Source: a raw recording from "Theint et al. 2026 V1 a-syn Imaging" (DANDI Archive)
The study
Lewy body dementias involve alpha-synuclein aggregates in cortical neurons and impaired visual perception. The authors inject primary visual cortex (V1) of Thy1-jRGECO1a mice with alpha-synuclein pre-formed fibrils, which seed aggregates, or a control solution, and image the awake mice through a cranial window over the following months.

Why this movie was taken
It is one of many recordings of spontaneous and visually evoked activity. Here mouse 432, awake and head-fixed, faces a black screen 3 months after injection; no stimulus is given. The file does not say whether it received fibrils or control. Upper layers of V1 are filmed. The red calcium indicator jRGECO1a brightens when neurons and their processes fire; it does not report aggregates. Left: fluorescence, fixed contrast. Right: same field, dF/F against each pixel's 30th percentile in this clip, 0% (black) to +98% (white); faint flickering grain is photon noise. Excerpt of raw frames 1365-1964 of 3000 (10 Hz), 4 averaged per frame: 150 frames, 0.4 s apart, 0-59.6 s, so fast events are blurred. Pixels 1.1 µm; each panel about 410 µm wide. Frames were rigidly aligned (largest shift 9 raw px); motion in depth remains, bleaching is uncorrected. Picture may be rotated or mirrored.

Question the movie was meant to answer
How active are V1 neurons without visual stimulation, and does cortical alpha-synuclein pathology affect this?

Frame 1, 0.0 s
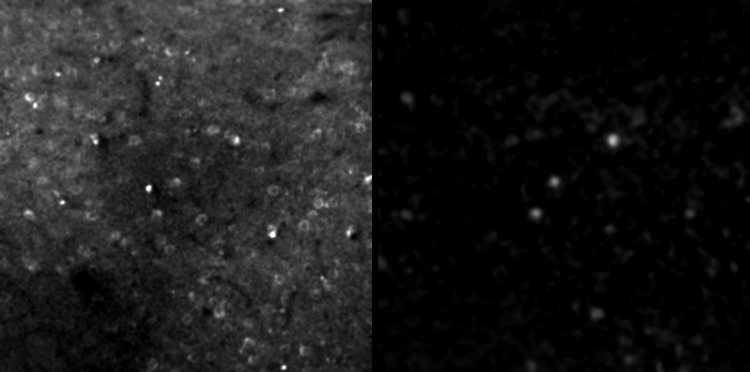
This is the upper part of primary visual cortex in an awake mouse, where Thy1-driven jRGECO1a labels mainly excitatory pyramidal neurons. Their cell bodies appear as rings because the indicator fills the cytoplasm and is largely kept out of the nucleus. The haze between them is neuropil, the mesh of dendrites and axons through which these cells exchange signals, and the dark streaks and patches are probably blood vessels or their shadows. The small, intensely bright spots may be indicator stored in lysosomes, as reported for jRGECO1a elsewhere, so resting brightness alone does not mean firing.

When a neuron spikes, calcium enters through voltage-gated channels and is then pumped out over hundreds of milliseconds, so dF/F follows recent spiking. With a black screen, activity should come mostly from recurrent cortical input and from arousal or movement. Alpha-synuclein aggregates could shift this balance by disturbing synapses or excitability, but this mouse's treatment is unknown.

At this moment the network is sparsely active. Three soma-sized spots stand clearly above their own baselines, a few others are weakly raised, and most of the visible neurons are quiet. The neuropil shows only faint patches, close to noise, so there is no sign of a population-wide burst.

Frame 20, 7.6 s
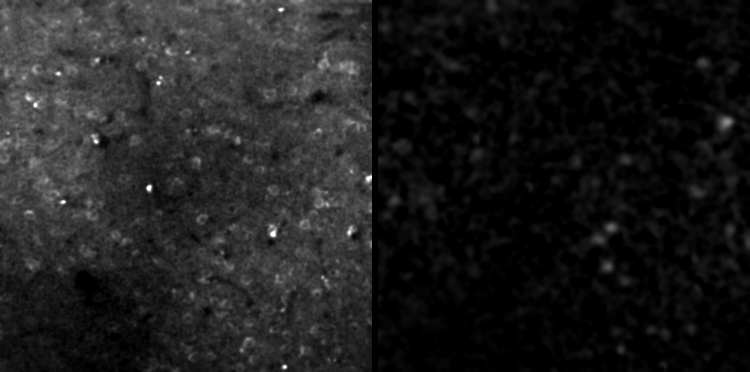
Activity is passing among different neurons in brief, separate bursts, and a few of the same neurons already return. The strongest of the three cells active at the start is back near baseline by 0.8 s, as expected when spiking stops and calcium is pumped out. At 0.8 s a neuron beside a stored-indicator spot exceeds the display's +98% limit; it is quiet at 1.6 s and bursts again at 2.8-3.2 s. A second neuron fires strongly at 1.6 s, stays quiet from 2.8 to 5.6 s, then exceeds the limit at 6.4 s and is quiet by 7.6 s. At 4.8 s several other somata are clearly active together.

Two cells near the second neuron are moderately active with it at 6.4 s, and one of them had also been active at 4.0 s. They may share input, but one coincidence cannot show that. The neuropil rises weakly and diffusely at times, by about 6% at 4.8 s and less now, which could be scattered synaptic activity or slight motion in depth.

One bright spot at the start was a firing neuron, since it dimmed; several others stay constant without dF/F, which fits stored indicator.

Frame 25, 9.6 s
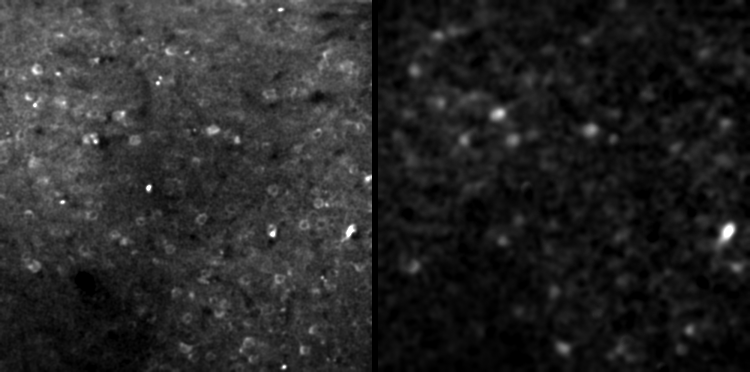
The network moves from neurons firing in turn to a broader, more synchronous episode. Up to 9.2 s activity still passes between scattered cells: a neuron at one edge of the field is active at 8.0 and 8.4 s and has largely decayed by 8.8 s. Two neighbours then rise together at 8.8 s; one peaks at 9.2 s and falls, while the other is still raised at 9.6 s, so it probably kept spiking.

At 9.6 s about a dozen somata are above baseline at once, including a loose cluster of newly active cells, and the neuropil between them rises across much of the field. Shared recurrent input or a change in arousal could cause this. Motion in depth could add to the diffuse rise, but most stored-indicator spots hold steady, and the brightest cells rise far more than their surroundings.

The strongest cell, beside one of the constant bright spots, begins at 9.2 s and exceeds the display limit by 9.6 s, probably a burst.

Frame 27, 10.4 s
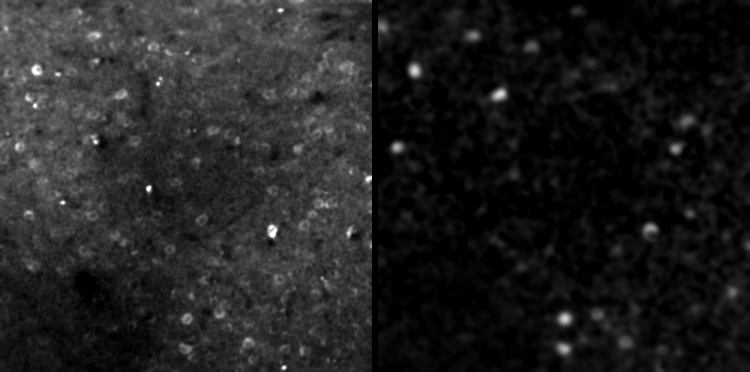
The shared rise in neuropil ends while firing continues in a largely different set of neurons, so the episode looks like a short shared drive rather than the start of a lasting synchronous state. The diffuse neuropil signal weakens by 10.0 s and is near baseline at 10.4 s, and the loose cluster of cells active at 9.6 s goes quiet with it. Slight motion in depth could still have contributed to that rise.

The bursting cell falls sharply by 10.0 s, probably because its spiking stopped. Another neuron, weakly raised at 9.6 s, then exceeds the display limit and is already declining at 10.4 s. By then several new somata are active, including one about 20 µm from a cell that was active at 9.6 s. One neuron dims and brightens again, suggesting renewed spiking.

A neuron touching a constant bright spot lights up as a crescent, probably because stored indicator raises the baseline there and reduces dF/F.

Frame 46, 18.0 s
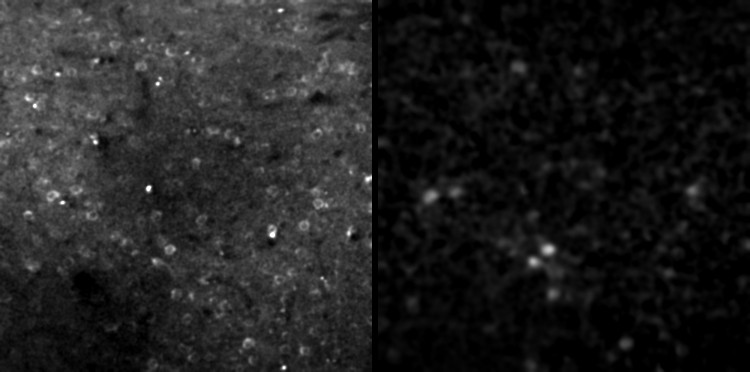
Firing drops to a brief lull, then returns through single-cell bursts and changing small groups of neurons. By 11.6 s nearly all the somata active at 10.4 s are back near baseline and the neuropil is quiet, which supports a short episode. One neuron breaks the lull almost alone, exceeding the display limit at 12.0 s and still strong at 12.4 s. Scattered cells are active again at 12.8 s.

At 14.4 s the neuropil rises weakly in part of the field with only modest somatic signals, whereas at 16.8 s several somata are clearly active over quiet neuropil. Somatic and neuropil activity are therefore only loosely coupled here, perhaps because neuropil also carries input from cells outside this plane, though motion in depth could contribute.

One neuron is weakly raised at 10.4 s, fires clearly at 14.0 s and equally at 16.8 s, and is weak at 18.0 s; another bursts at 16.0 s and is still raised at 16.8 s. Some cells are thus recruited repeatedly. Neighbours about 20 µm apart are active together at 15.6 s, and a different close pair at 18.0 s. Shared local input is possible, but chance is not excluded.

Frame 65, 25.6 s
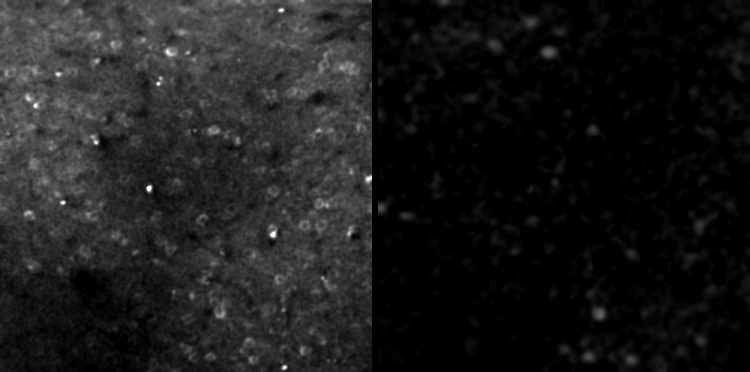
Firing keeps changing hands, but individual neurons now burst strongly and repeatedly, and the neuropil swells several times. At 18.8 s about ten somata and the neuropil rise together, the neuropil by about 8%, and this fades over the next second. A neuron near the field's centre exceeds the display limit at 20.0 s, is near baseline at 21.2 s, exceeds it again at 21.6 s, is near baseline at 23.2 s and bursts a third time at 24.4 s. Its outline stays visible throughout, so each dip probably marks a pause in spiking after calcium was cleared. Another neuron, about 190 µm away, bursts with it at 20.0 and 21.6 s. They could share input, but two coincidences cannot show that. At 20.4 s a further soma exceeds the limit and is quiet by 21.6 s.

At 24.4 s about a dozen somata and the neuropil rise together, resembling the 9.6 s episode; the neuropil has more than halved by 24.8 s and both are low by 25.6 s, again pointing to a brief shared drive. Cell outlines match about as well at 23.2 and 25.6 s as in other steady stretches, so motion in depth probably explains little of these changes.

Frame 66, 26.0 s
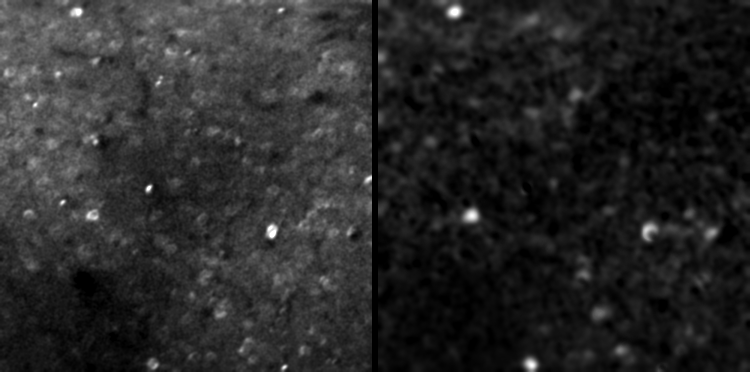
A new set of neurons becomes strongly active within 0.4 s, but the tissue also seems to shift in depth, so not all of this change can be read as firing. The neurons active at 25.6 s fade or weaken, while four others, widely spaced across the field, rise, two of them to near the display limit. One of these already had a faint outline at 25.6 s, so its rise is most likely real spiking. Another lights up as a crescent around a stored-indicator spot, like the crescent seen at 10.4 s. The other two had little visible outline before and could have been silent and dim, or partly brought into the plane.

The neuropil rises diffusely by about 10%, as much as at 9.6 s. At the same time many resting cell outlines blur or disappear and several small stored-indicator spots dim, which favours motion. The mouse probably moved. In other work, arousal first depolarizes V1 (PMC5883328), but only about a quarter of its layer 2/3 excitatory neurons responded to running in darkness (PMC5030095), so movement need not have driven this firing.

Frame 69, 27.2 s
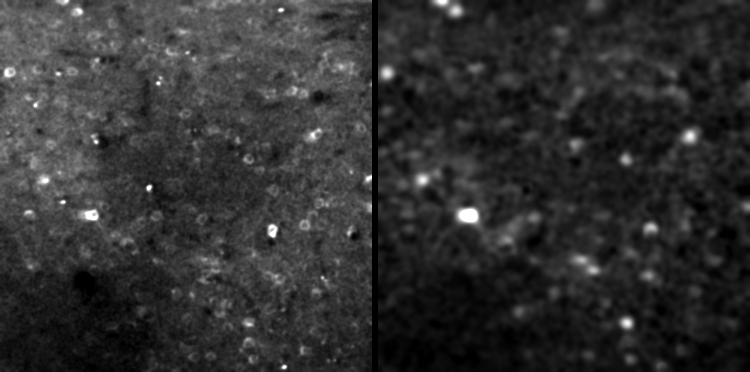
The network stays in a shared episode for another moment, drops to a brief quiet phase, and then enters a stronger one, with many neurons bursting as the neuropil rises. At 26.4 s the neuropil is still about 11% above baseline; the cells strongly active at 26.0 s weaken, while others replace them, one near the display limit. The outlines are only partly sharp at that moment, so motion may add to it. By 26.8 s the neuropil has fallen to about 4%, yet that neuron still fires strongly and a second, widely spaced one has joined it. At 27.2 s the second has largely gone quiet and the first is fading, while at least six other somata light up and the neuropil rises by about 15%.

The strongest had been active at 26.0 s and low for the next two frames, with its faint outline still visible, so it probably paused and then burst again. Its signal is wider than one soma, perhaps including a proximal process or an active neighbour.

At 26.4 s one soma brightens with a streak attached, probably a dendrite lying in the plane. Resting outlines are sharp again by 27.2 s, so the new neuropil rise is likely to include real synaptic activity, although residual depth motion remains possible.

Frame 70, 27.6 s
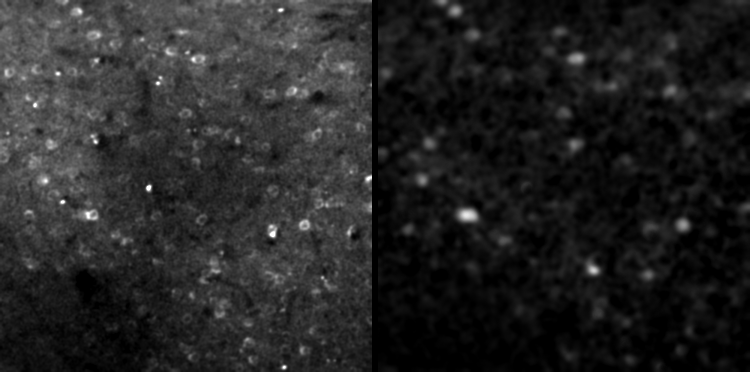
The shared episode subsides, and firing passes again to scattered neurons, as it did after 9.6 and 24.4 s. The neuropil falls by about half within 0.4 s while several cells active at 27.2 s fade, so the common drive was probably brief, though the neuropil is not yet back to baseline. The strongest neuron drops below the display limit but remains bright, consistent with calcium being cleared after its burst, perhaps with some continued spiking. Its soma now shows as a ring with an adjoining segment, and the two dim together, which fits either a proximal process or a coactive neighbour.

Other neurons become more active. One whose ring was already visible at 27.2 s brightens, so its rise is probably real spiking. In a pair about 20 µm apart, one cell strengthens as the other fades, so even close neighbours can diverge. A few cells gain or lose outlines, but across the field the outlines match those at 27.2 s as closely as in any steady stretch, so motion in depth is a minor contributor to this turnover and to the neuropil fall.

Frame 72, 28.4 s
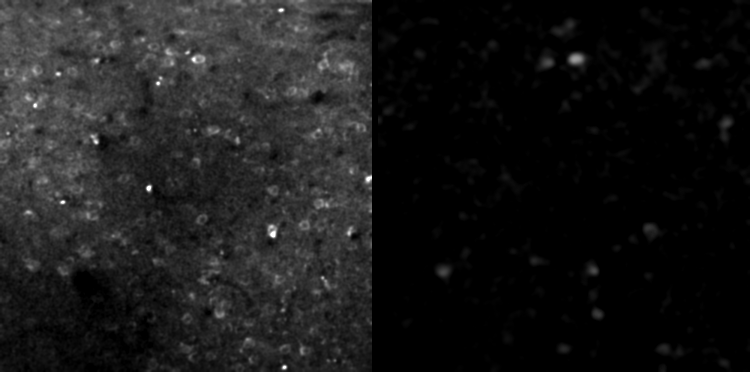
The network drops into a deeper lull, with one neuron bursting as the rest go quiet. The neuropil keeps falling, and by 28.4 s most of it lies at or below its baseline, so whatever shared drive raised it at 27.2 s has probably gone. The strongest cell at 27.6 s is weak by 28.0 s and near baseline at 28.4 s, as expected once spiking stops and calcium is cleared.

A neuron already moderately active at 27.6 s exceeds the display limit at 28.0 s, then declines but remains the brightest. Its ring stays visible throughout, so this is very likely a real burst, in an otherwise quiet neighbourhood. At 28.4 s a cell about 35 µm away rises weakly as it fades, which may be chance.

A few other somata are weakly raised. Cell outlines are sharp and the tissue lies close to its usual depth at 28.4 s, so most of this silence is probably real, even though a few rings have come and gone.

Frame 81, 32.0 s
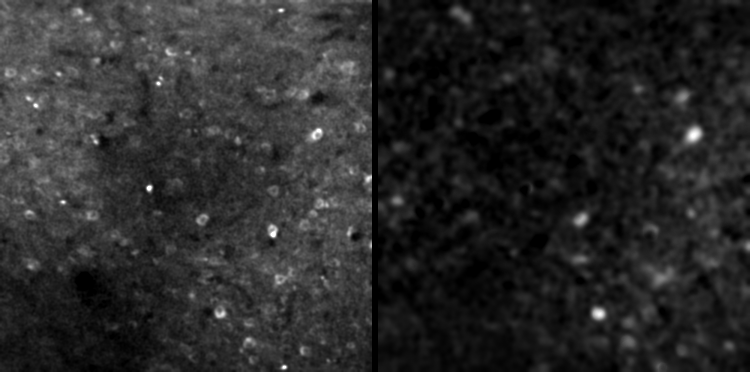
The network stays in its lull for about a second, then activity rebuilds until several neurons burst over a raised neuropil. At 29.2 s almost the whole field lies below baseline, and by 29.6 s the cell that burst at 28.0 s has gone quiet and only a few somata are weakly raised. One neuron fires strongly at 30.0 s. At 30.4 s half the field lies at or below baseline, while small groups of neurons fire modestly in the other half. A faint neuropil rise at 30.8 s comes with several scattered active somata, but is mostly gone by 31.2 s, leaving two of those cells still bright.

At 32.0 s the neuropil rises again, unevenly, and three widely spaced neurons respond strongly. Their rings were already visible at 28.4 s, so these are probably real bursts; one had also been weakly active at 28.8 s, quiet from 30.0 to 31.2 s, and was already rising at 31.6 s. Many other outlines fade now and several stored-indicator spots dim, so the tissue has probably shifted in depth, and the neuropil rise is weaker evidence of shared drive.

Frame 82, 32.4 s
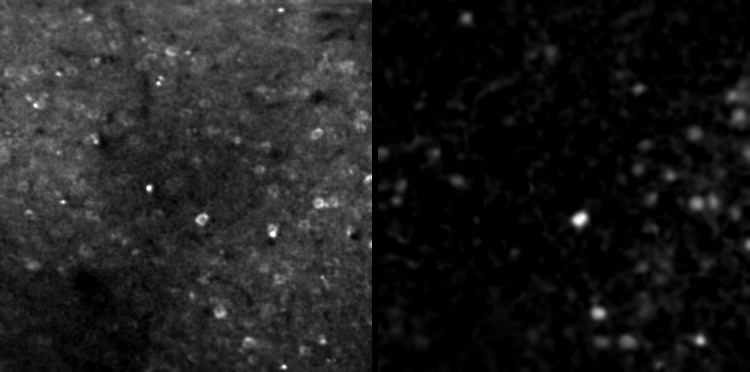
The raised neuropil collapses within 0.4 s, but firing does not stop: one neuron's burst strengthens, and about a dozen others become modestly active, mostly in the same half of the field. Of the three neurons bursting at 32.0 s, the one near the field's centre now exceeds the display limit. Its ring stays clear and it brightens while its surroundings dim, so continued spiking is the best explanation. The second falls sharply and the third declines but stays bright, consistent with calcium clearance after spiking slowed or stopped.

The newly raised cells include a pair about 20 µm apart, which may share local input. However, both gained clearer outlines only now, while other rings faded and a dark vessel-like streak reappeared. Some of this recruitment may therefore be cells entering the plane. The same depth shift could exaggerate the neuropil fall to or below baseline, so this is only weak evidence that a shared drive has ended.

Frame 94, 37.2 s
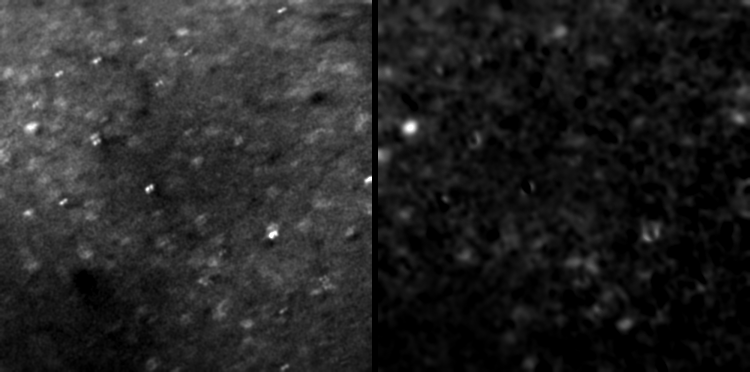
The network settles into sparse firing for about three seconds, broken by single-cell bursts, before the tissue begins to move. By 33.2 s the central burst and most of the modestly active cells have subsided. Resting outlines stay fairly sharp through 35.6 s, so this quiet, with the neuropil never more than a few percent above baseline, is good evidence of low activity.

One neuron at the edge of the field exceeds the display limit at 34.0 s, is near baseline at 34.8 and 35.6 s, rises at 36.0 s and bursts again at 36.4 s. The central cell also returns, beyond the limit at 36.0 s and already decaying at 36.4 s. Such repeats suggest that a few neurons are especially excitable or share a recurring input. Outlines blur at 36.0 s and sharpen at 36.4 s, so the tissue was already shifting, but both cells far outshine that blur.

At 37.2 s the stored-indicator spots double and rings smear, showing rapid tissue movement within the averaged frame, probably because the mouse moved. The diffuse neuropil rise is therefore ambiguous: movement-linked arousal could contribute, but motion alone might produce it. One cell, modestly active at 35.6 s, now far outshines its surroundings, so it is probably bursting.

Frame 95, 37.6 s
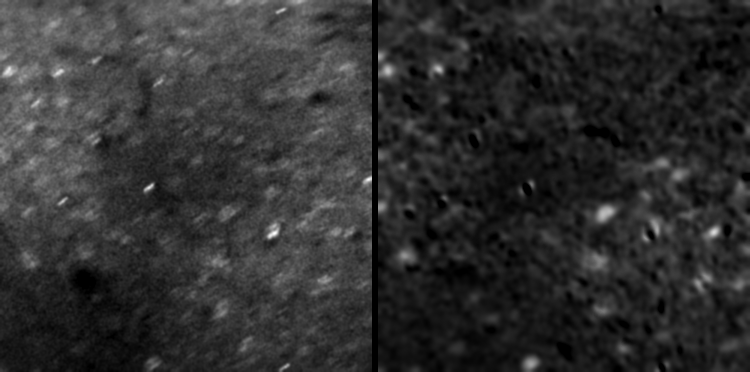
The mouse is probably still moving, and the cortex may be entering a shared episode with it, but the tissue shift prevents a firm reading. The stored-indicator spots have changed from doublets to slanted streaks, so the tissue was still moving during this average. The neuropil rises further across much of the field, which would fit arousal-linked input, though motion could also produce it.

Several somata brighten. The safest candidate for real spiking is a neuron at the field's edge that was already weakly raised at 37.2 s and now strengthens. A larger soma nearer the centre also rises strongly, without a matching dark patch beside it, but it had little outline before and may have entered the plane. Another bright cell has a dark twin alongside, and slivers flank a stored-indicator spot; both suggest sideways displacement rather than firing.

The cell I called probably bursting at 37.2 s is gone, outline included. Calcium clearance alone should leave its outline, so it probably left the plane, and motion may have exaggerated its earlier signal.

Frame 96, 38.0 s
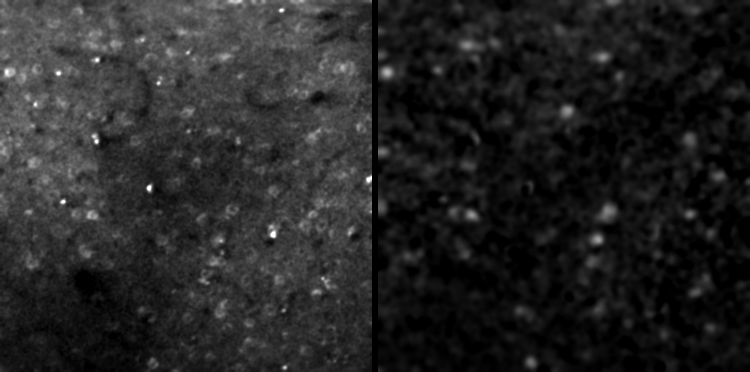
The fast movement has paused, and the neurons now show scattered, moderate firing over a neuropil that is still raised. Stored-indicator spots are compact again and rings are sharper. The neuropil has fallen by half in the same 0.4 s, to about 8% above baseline, so motion could have produced much of the 37.6 s rise, but it remains higher than in the quiet before the movement. That remainder could be arousal-linked synaptic activity, or a changed depth.

Two candidates from 37.6 s pass a useful test. The larger soma nearer the centre and the neuron at the field's edge both remain raised, now with visible outlines, so they were probably firing. The soma is somewhat dimmer, which could be calcium clearance or the change in plane. The bright cell with a dark twin and the slivers beside the stored-indicator spot have vanished, as expected for displacement.

About a dozen other somata are modestly raised, including one about 30 µm from the larger soma. Dark, curved vessel-like streaks have also appeared, however, so a changed depth may contribute to this recruitment.

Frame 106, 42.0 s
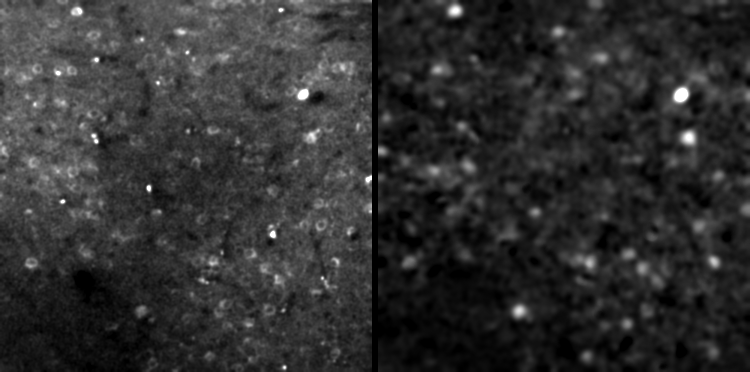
The network keeps firing in tissue that has not fully settled, quietens, then enters another shared episode. From 38.4 to 40.8 s the neuropil stays about 7-11% above baseline and more somata are raised than before the movement. Soma rings blur into discs during much of this time, and stored-indicator spots smear or double at 40.4 s, so the mouse was probably moving again. Sustained arousal-linked firing would fit, but so would cells brought into the plane.

The larger soma near the centre peaks at 38.8 s and stays bright until 39.6 s, longer than one calcium transient should last, so it probably kept spiking. A neuron beside a stored-indicator spot lights as a partial ring at 39.2 and 40.8 s, and one at the field's edge exceeds the display limit at 40.4 s. By 41.2 s few cells remain clearly raised, though blur may deepen this lull.

At 42.0 s the neuropil rises by about 15% and many somata join. One neuron, modestly active from 38.8 to 40.0 s, far exceeds the display limit, probably a strong burst; another about 50 µm away also fires strongly. Sharp rings and compact stored-indicator spots argue against fast motion, making shared input more credible than at 37.6 s, although altered vessel-like streaks show that depth still differs.

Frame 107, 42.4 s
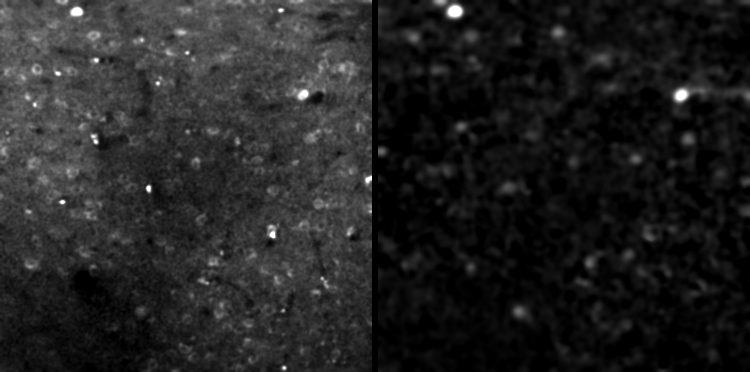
The shared episode subsides within 0.4 s, as the earlier ones did, while two neurons stay strongly active. The neuropil falls by more than half, to about 6% above baseline, and most somata dim with it, so the common drive was probably brief. The strongest neuron still exceeds the display limit, though its bright area shrinks slightly. The other strong cell about 50 µm away drops sharply, consistent with calcium clearance after spiking slowed or stopped. A neuron at the field's edge, already bright at 42.0 s, strengthens as its surroundings dim, so it probably kept spiking.

A faint line now runs about 75 µm from the strongest soma. It could be an active dendrite, and a similar line was present at 40.0 s, when this soma was also raised, which favours that reading. A shifted vessel edge is still possible because a dark vessel-like patch lies beside it. Some rings have faded, others have sharpened, and new dark streaks have appeared. A depth shift may therefore exaggerate the fall and explain a few weak, newly raised cells.

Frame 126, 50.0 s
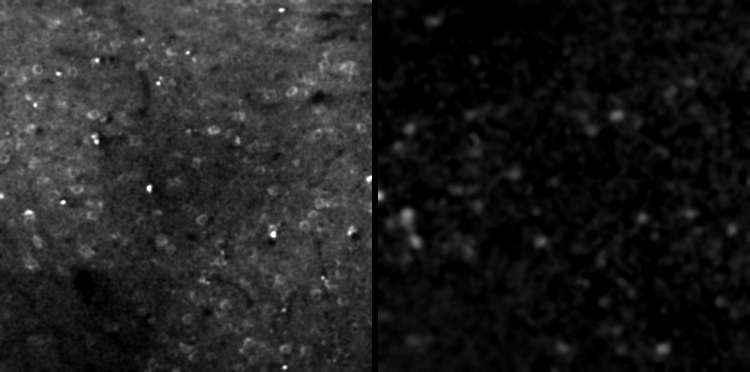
After the shared episode the network alternates between single-neuron bursts and near silence, with a modest broader rise midway. The strongest neuron declines steadily and is weak by 43.6 s with its ring still visible, so it probably stopped spiking and cleared its calcium. The faint line weakens in step with it while the dark patch stays, which favours a dendrite over a vessel edge. The neuron at the field's edge dips at 42.8 s, bursts again to 43.6 s and is weak at 44.0 s.

A cell nearer the centre, whose ring was already visible, fires at 43.6 s and exceeds the display limit at 44.0 s. By 44.4 s no neuron is clearly active and the whole field lies about 8% below baseline, the deepest lull so far; rings are very sharp, so this silence is credible. At 44.8 s another neuron exceeds the limit, with the neuropil raised on one side and below baseline on the other, perhaps from regional input.

At 46.8 s the neuropil rises by about 8% and the edge neuron bursts again, between quieter moments at 46.4 and 47.6 s. One neuron then fires almost alone at 48.8 s and is quiet by 50.0 s, when two others, about 30 µm apart, are moderately active.

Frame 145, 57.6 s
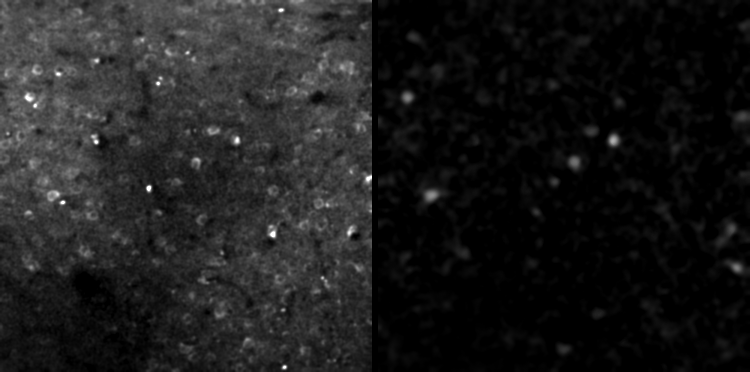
The network stays in sparse, rotating activity, with no episode as broad as that at 42.0 s, though the neuropil is modestly raised for about two seconds. The pair active at 50.0 s is near baseline by 51.2 s, after one member brightened again at 50.4 s. Between 51.6 and 53.2 s the neuropil rises to about 7%, with a dip at 52.0 s, while several scattered somata are active at 51.6 s. A neuron beside a small stored-indicator spot exceeds the display limit at 52.4 s, is quiet by 53.6 and at 55.2 s, bursts again at 56.4 s and is fading at 57.6 s. The spot beside it persists throughout, so repeated spiking is more likely than motion in depth.

Two widely spaced neurons fire strongly together at 54.8 and 55.2 s over quiet neuropil. One member of the earlier pair is weakly active at 55.2 s and stronger at 56.4 s, now with a different neighbour that lights as a crescent. Elsewhere, two cells about 25 µm apart peak separately, at 55.2 and 57.6 s. Close neighbours therefore do not form fixed pairs here; shifting inputs or chance would explain their coincidences.

At 57.6 s the neuropil is quiet while four scattered somata remain clearly active, again showing loose coupling.

